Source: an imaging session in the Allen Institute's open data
# A sharply tuned visual neuron whose sampled inputs add up to little tuning, and that may synapse on itself

A neuron in visual cortex responds to some orientations and ignores others. The simplest explanation is that it receives more excitation at the orientation it prefers. For the dendrites recorded here, that explanation fails. Their synapses were individually selective, yet together they delivered the same amount of glutamate for the cell's preferred gratings as for the rest. The cell nevertheless responded clearly to its preferred gratings and hardly at all to the others. Its preference could be partly recovered by weighting the inputs according to how they rose and fell with it from trial to trial.

One input stood apart from all the others. It released glutamate so faithfully with the cell's own activity that it may come from the cell's own axon.

## The cell and the experiment

A cortical pyramidal neuron collects thousands of excitatory synapses, mostly on dendritic spines. When it fires, the spike travels back into the dendrites and lets calcium in. Glutamate on a dendrite's surface therefore reports its inputs, and calcium shared across branches reports, approximately, its output.

Both were imaged at once in the primary visual cortex of one three-month-old male mouse, with the green glutamate sensor iGluSnFR4s and the red calcium sensor RCaMP3. Two fields, 130 and 134 µm deep, held six stretches of spiny dendrite, roughly 280 µm in all. They carried 363 sites of glutamate release. Neighbouring sites share some signal, so the number of distinct synapses is probably smaller.

All six stretches shared the same calcium transients, which were nearly absent from the surrounding tissue. I therefore treat them as one neuron, presumably pyramidal, and take that calcium as its firing. The cell body was not recorded, so both points are inferences.

For 19 minutes the mouse watched full-field gratings drifting in eight directions at two cycles per second. Each lasted 2 s and was followed by 1 s of grey screen, or 2.6 s after every ninth trial. Each direction, and a blank trial, came 40 times. Glutamate began to rise about 60 ms after a grating reached the screen. Responses below are percentage changes in fluorescence relative to blank trials.

## Selective inputs add up to an almost unselective total

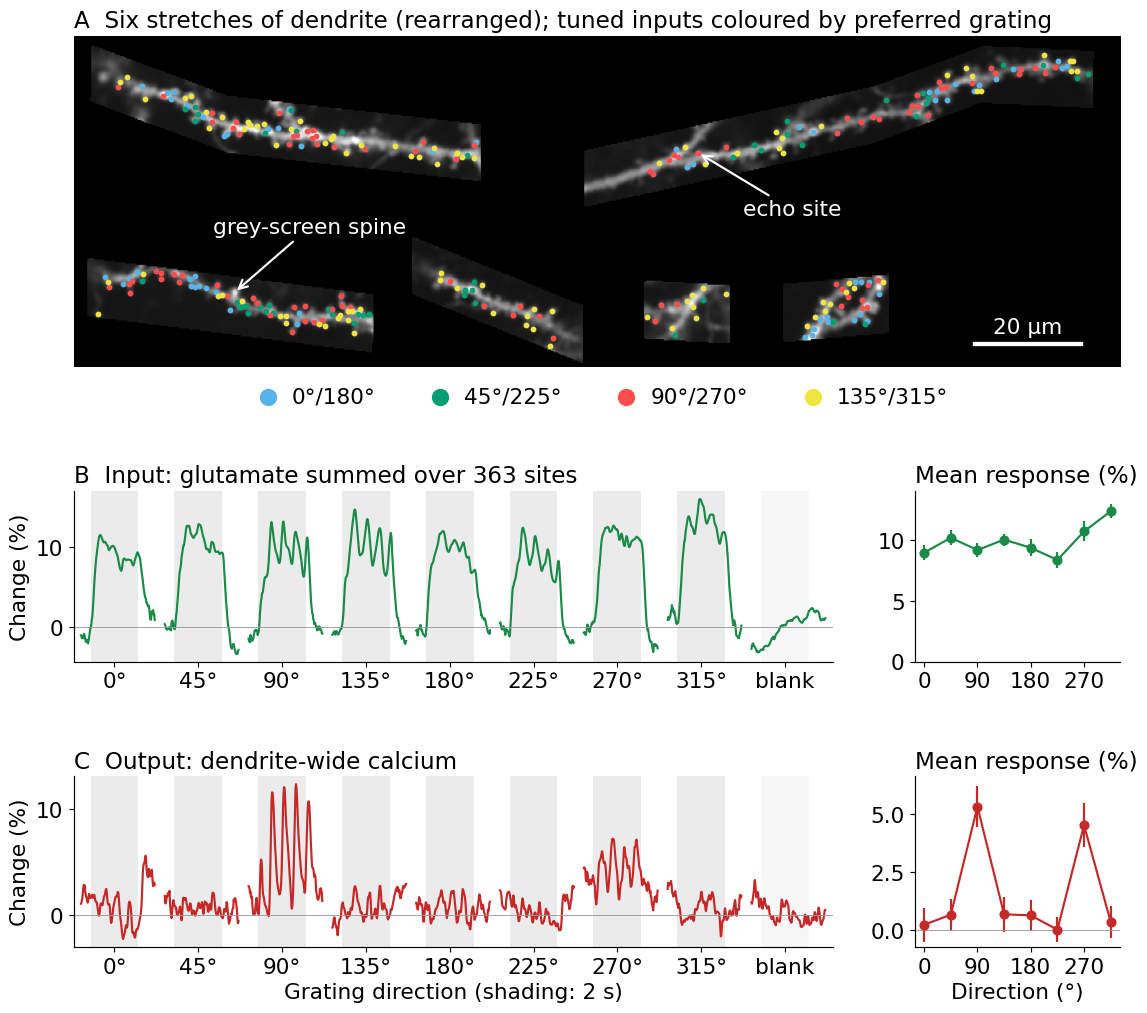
Most inputs were selective: 293 of the 363 sites (81%) were both excited by gratings and tuned for direction. A typical tuned site brightened by 27% for its best direction, measured on trials not used to choose that direction. It gave about a quarter as much to gratings at right angles. Together the sites identified the direction on 319 of 320 held-out trials. Their contributions were unequal, and for any one grating the strongest tenth supplied about 40% of the evoked glutamate.

The cell preferred one orientation, drifting either way: 90° and 270°. Calcium rose by 4.9% for these two gratings and by 0.4% for the other six, which was indistinguishable from blank trials. The exact values depend on subtracting the glutamate sensor's light from the red signal, but the gap of about four points barely does. Calcium was already somewhat raised before 270° trials, so the size of that response is less certain.

Summed glutamate rose by 9.9% for the preferred pair and 9.8% for the other six, a ratio of 1.01 (95% interval 0.89 to 1.12). The largest total, 12.3%, came at 315°, which the cell nearly ignored. Counting only the strongest tenth of sites did not help; their ratio was 0.81. A head count gave only a weak hint. Of the tuned sites, 32% shared the cell's orientation, against 25% for an even split, but just as many preferred the 135°/315° orientation.

A spike threshold can turn a small bias in input into sharp tuning, but here it would select the wrong grating. Earlier imaging of spine calcium found that summed spine responses tend to predict a neuron's preferred orientation (Chen and colleagues, 2013). Glutamate imaging differs in that it reports what arrives, regardless of how strongly the spine responds. The missing selectivity could lie in synaptic strength, in inhibition, or on the many dendrites outside the recording. A sample this size could miss a bias of about a quarter across the whole tree.

## Synchrony among inputs does not explain the preference

Inputs could also select a grating by arriving together. Nearly all sites (94%) pulsed in time with the passing bars for at least one direction. At 90° the cell did too, with one sharp calcium peak per cycle. This is the behaviour of a classical simple cell, which is sensitive to where the light and dark bars fall.

At 90° the inputs were partly in step. When their rhythms were added, 34% of the modulation survived, compared with 9% for random timing. On average they peaked 110 ms into each 500 ms cycle, and calcium peaked at 116 ms.

The other directions contradict a pure timing account. The inputs were even better synchronised at 135° and 225°, where 46% and 42% of the modulation survived, and the cell barely responded to either. At 270° their rhythms cancelled almost completely, leaving 2%. Yet the cell responded nearly as strongly on average as at 90°, and still pulsed, at about half the depth.

In layer 4, thalamic excitation is known to carry orientation in its rhythm even when its total is untuned (Lien and Scanziani, 2013). On these dendrites, synchrony may be why the 90° response is so sharply pulsed and the 270° response smoother. It cannot be the whole reason for the preference.

## One release site echoes the cell's own firing

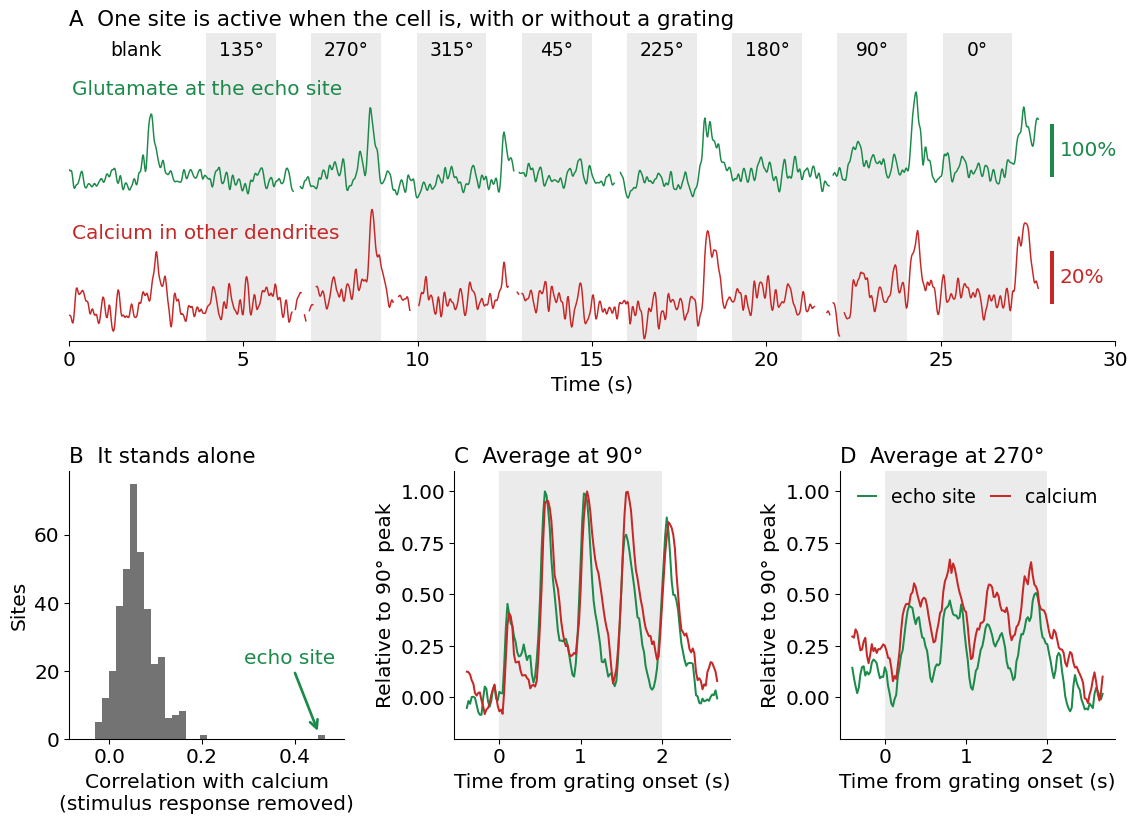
Once the average response to each grating is subtracted, what remains is each synapse's trial-to-trial fluctuation. A typical site's fluctuations correlated with the cell's calcium at 0.06, and the second-best site reached 0.21. One site, on the edge of a dendrite near a branch point, reached 0.45. I call it the echo site.

That calcium was measured on other dendrites, in the other field, so local mixing of light cannot explain the link. For scale, calcium in the two fields correlated at 0.49. This single site tracked the cell better than the sum of the other inputs did (0.39).

It also copied the cell's tuning. It brightened by 29% at 90° and 20% at 270°, and by no more than 5% for any other direction. Its average time course across all gratings matched the calcium at a correlation of 0.89. During 69% of the cell's large calcium events it was unusually active, meaning in the top tenth for that moment of that stimulus. The median site managed 17%. For events on the grey screen, where no grating could drive both, the echo site reached 88%.

The link held in both halves of the session (0.46 and 0.44), when the mouse was still, and after allowing for brain movement. The five sites within 3.5 µm of it showed nothing similar, with correlations of 0.01 to 0.06.

My best guess is an autapse, a synapse made by a neuron's axon onto its own dendrite. In slices of mouse prefrontal cortex, functional autapses were found in 11.5% of layer 2/3 pyramidal cells and 56% of layer 5 cells, where they promoted burst firing (Yin and colleagues, 2018; PMC6244208). Two alternatives remain. The cell's axon may brush past this dendrite while contacting another neuron. Or the site may belong to a partner neuron that fires in near lockstep with this one. The echo site led calcium by about 20 ms, as did the summed input. A slower calcium signal would produce that lead even for the same spike, so timing cannot decide.

## Inputs that fluctuate with the cell carry part of its preference

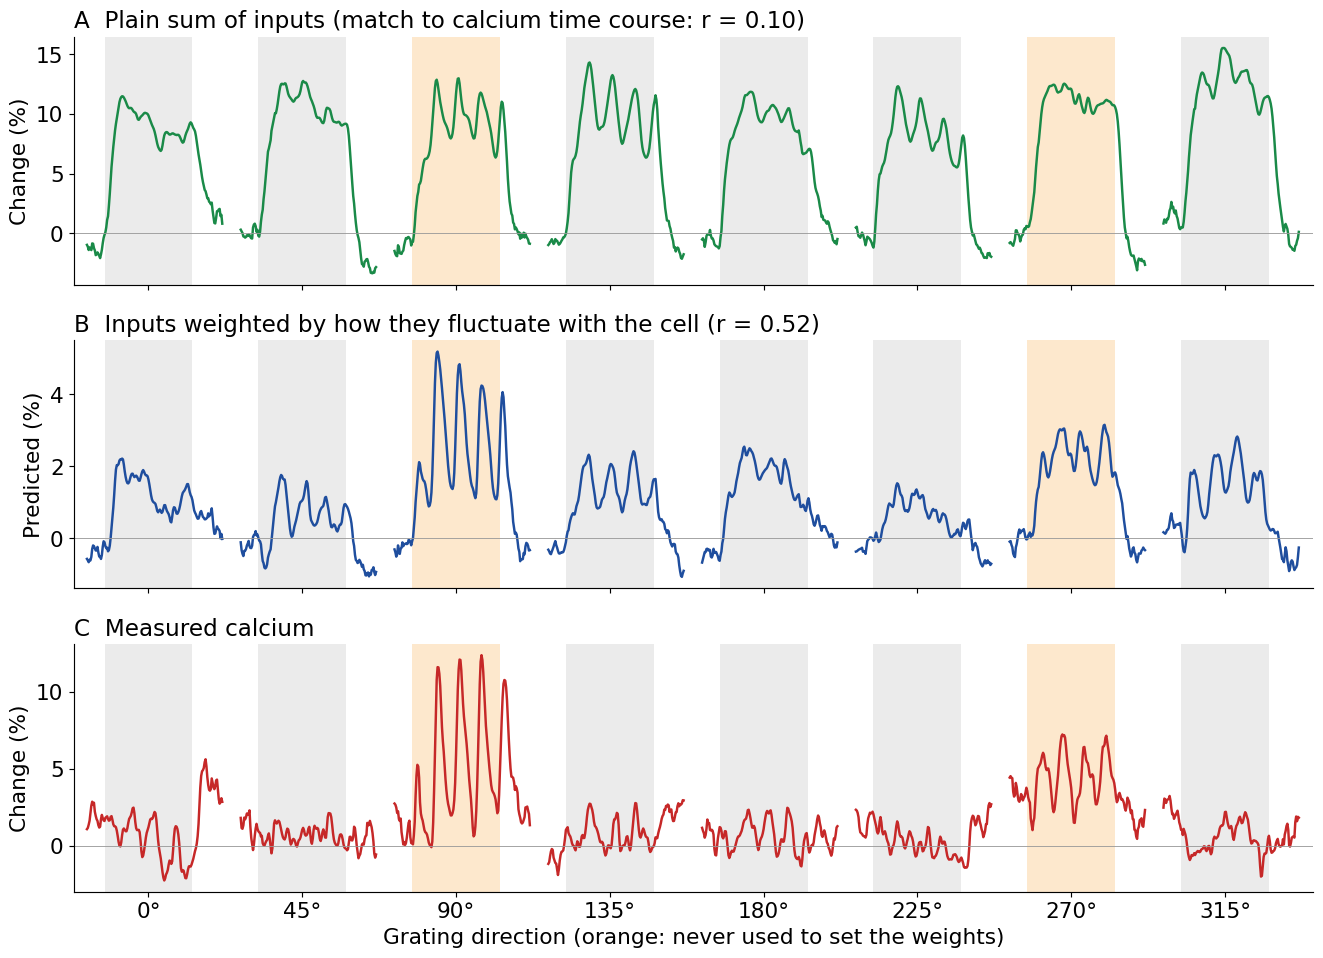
The remaining inputs were each only weakly tied to the cell, but those ties were informative. I set aside the echo site and its closest neighbours. Each of the other 358 sites received a weight according to how well its fluctuations predicted the cell's fluctuations, using only the six non-preferred gratings. Neither the preferred gratings nor the cell's average tuning played any part in the weights.

The weighted input nonetheless preferred 90° and 270°. Its tuning curve matched the cell's at a correlation of 0.87, against 0.04 for the plain sum. Its full time course matched at 0.52, against 0.10 for the plain sum and 0.13 for shuffled weights (p = 0.002). It also roughly recovered the different timing of the two preferred responses. It peaked 120 ms into the cycle at 90° and about 265 ms at 270°, where calcium peaked at 116 and 326 ms.

The tuning match was 0.73 and 0.88 with weights from the two halves of the session, and 0.88 when the mouse was still. It fell to 0.65 if slow drifts were counted as fluctuations. Without the 20 most heavily weighted sites it was still 0.79, so the likeness is not confined to a handful of inputs.

The account is incomplete. The weighted input favoured the preferred gratings only twofold, and it predicted responses to gratings the cell ignored. A spike threshold could plausibly supply the remaining sharpening. About 40% of the weights were negative, which cannot describe the strength of an excitatory synapse; positive weights alone gave a match of 0.69 and a 1.4-fold preference. Weights taken from fluctuations on the grey screen recovered the tuning curve poorly (0.5 at best). There were half as many data, but the relevant inputs may also reveal themselves only under visual drive.

Other work shows that a few strong connections, from neurons with similar receptive fields, dominate a cell's local excitation (Cossell and colleagues, 2015). This cell is compatible with that picture. However, the weights here are correlations and do not measure synaptic strength. They could equally mark neurons that share the cell's own sources of drive.

## Like inputs do not gather beyond about 3 µm

A dendrite could amplify a minority of its inputs by placing them side by side. These dendrites showed no sign of that beyond the shortest distances. Tuning curves correlated at 0.51 for sites less than 1.5 µm apart, and at 0.19 for sites 1.5 to 3 µm apart. From 3 to 10 µm the correlation was 0.00, no greater than between separate stretches of dendrite (0.02).

The short-range similarity is what optical blur and spreading glutamate would produce, although true pairs of neighbouring synapses cannot be excluded. Calcium also ignored the local mix of inputs. Summed glutamate peaked at five different directions across the six stretches, but calcium in every stretch was largest for 90° and 270°. That is expected if spikes from the cell body impose one signal on the whole tree.

## The cell fires sparsely, and more after the wrong grating than during it

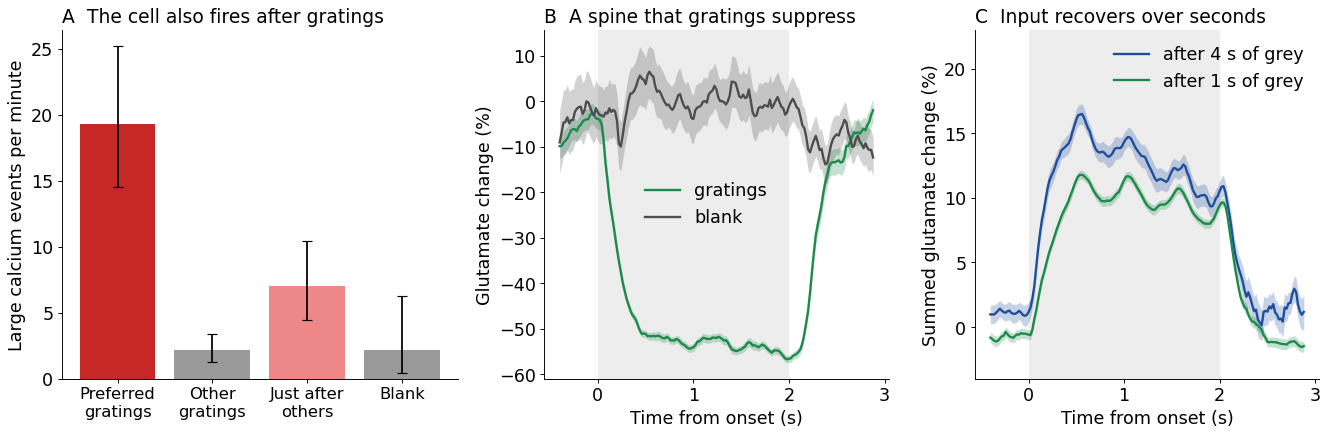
The cell produced 122 large calcium events in 18 minutes of usable recording, with a median size of 26%. These are probably bursts, and single spikes would mostly be missed. Even the best grating evoked one on only 22 of 40 trials, and 270° did so on about a third. The largest event of all, 86%, came in the half minute before any grating had been shown, when events ran at about 20 per minute.

Events occurred 19 times per minute during preferred gratings. During other gratings they occurred 2.1 times per minute, despite the 10% rise in glutamate. Blank trials gave a similar rough estimate, and all the longer grey pauses together about 4 per minute. In the second after a non-preferred grating ended, the rate was 7.0 per minute, triple that during the grating (24 events, p = 0.0002). Average glutamate had by then fallen back to its blank level. Only two of those 24 events came near a wheel movement.

A third of them followed one direction, 0°, nearly all about 0.3 s after it vanished. That looks like a visual response to the disappearance of that particular pattern. The rest were scattered through the second after the other five gratings.

Events were also accompanied by less input after a grating than during one. Summed glutamate stood 24% above the blank level at events during non-preferred gratings, but only 8% above it at events just afterwards.

My guess is inhibition, which was not measured. Gratings would recruit inhibition along with excitation, cancelling most of the broad glutamate drive. When the grating disappears, that brake would lift and a modest input could fire the cell. Inputs that respond to a grating's disappearance could do the same, especially after 0°.

## Gratings suppress the brightest input

Averaged over directions, gratings excited 234 sites and suppressed only five. One of those five, a prominent spine, was the brightest site in the recording on the grey screen. Every direction dimmed it, by 41 to 57%, and it fell below its average blank level on all 320 grating trials. It was halfway down 0.18 s after a grating began, and halfway back 0.3 s after the grating ended. In absolute fluorescence, its change averaged over directions was the largest of any site, about twenty times the median. Only two sites changed more even for their best direction.

Its axon evidently releases glutamate at a high rate when the screen is featureless and largely stops when contrast appears. Such suppressed-by-contrast neurons are known in the mouse retina, thalamus and cortex, and the source of this one is unknown. On the grey screen its fluctuations were the third most closely tied to the cell's calcium. It may help drive the firing that follows gratings, though that is a guess.

## Each grating leaves a brief, general dip in input

Summed glutamate sagged during a grating, from 11.2% in the second cycle to 9.3% in the fourth. When a blank trial followed, it could be seen to dip about 3% below the blank level and climb back over the next two seconds. Gratings can also dim green fluorescence through changes in blood vessels (eLife, 2025; PMC12119086). That may contribute here, although the green background beside the dendrites dipped only a third as much.

The next response reached a lower level. A grating that followed 1 s of grey raised glutamate to 9.4%, whereas one that followed 4 s of grey raised it to 12.5% (p < 0.001). Nearly all of that gap came from the lower starting point, since the rise itself was the same, 11.2 against 11.4 points. Only in the first half second, when the levels were 8.1% and 12.9%, was the rise also smaller.

It mattered little which grating had come before. A site that had just been driven by its favourite direction lost only a further 1 to 2% of its best response, although the same grating almost never came twice running. Depletion of vesicles at recently active synapses should have been more specific. My guess is a general lull in the firing of the supplying network.

Slower changes were modest. The summed response fell from 10.6% in the first quarter of the session to 8.8% in the last, while individual tuning curves stayed similar (median correlation 0.78). The sensor dimmed by 8% over the same period, and the mouse was most restless near the end, so this decline need not be adaptation.

The mouse moved the wheel only about 7% of the time. On the 29 trials with movement, glutamate was 2 to 3 percentage points higher and calcium 1.5 points higher. Removing those trials left the central contrast intact: calcium rose 4.6% for the preferred gratings and 0.4% for the others, for nearly the same total glutamate.

## What this cell suggests

These dendrites receive nearly complete information about grating direction, and the neuron passes on a narrow part of it. Neither the amount of glutamate, nor its overall rhythm, nor its arrangement along the branches predicted which part. The best guide was which inputs shared the cell's own fluctuations. My working guess is a broad excitatory drive, largely cancelled by inhibition, with a scattered set of like-minded inputs deciding when the cell fires. That picture rests on a fraction of one dendritic tree in one mouse, and the unrecorded branches may supply a tuned total that these do not.

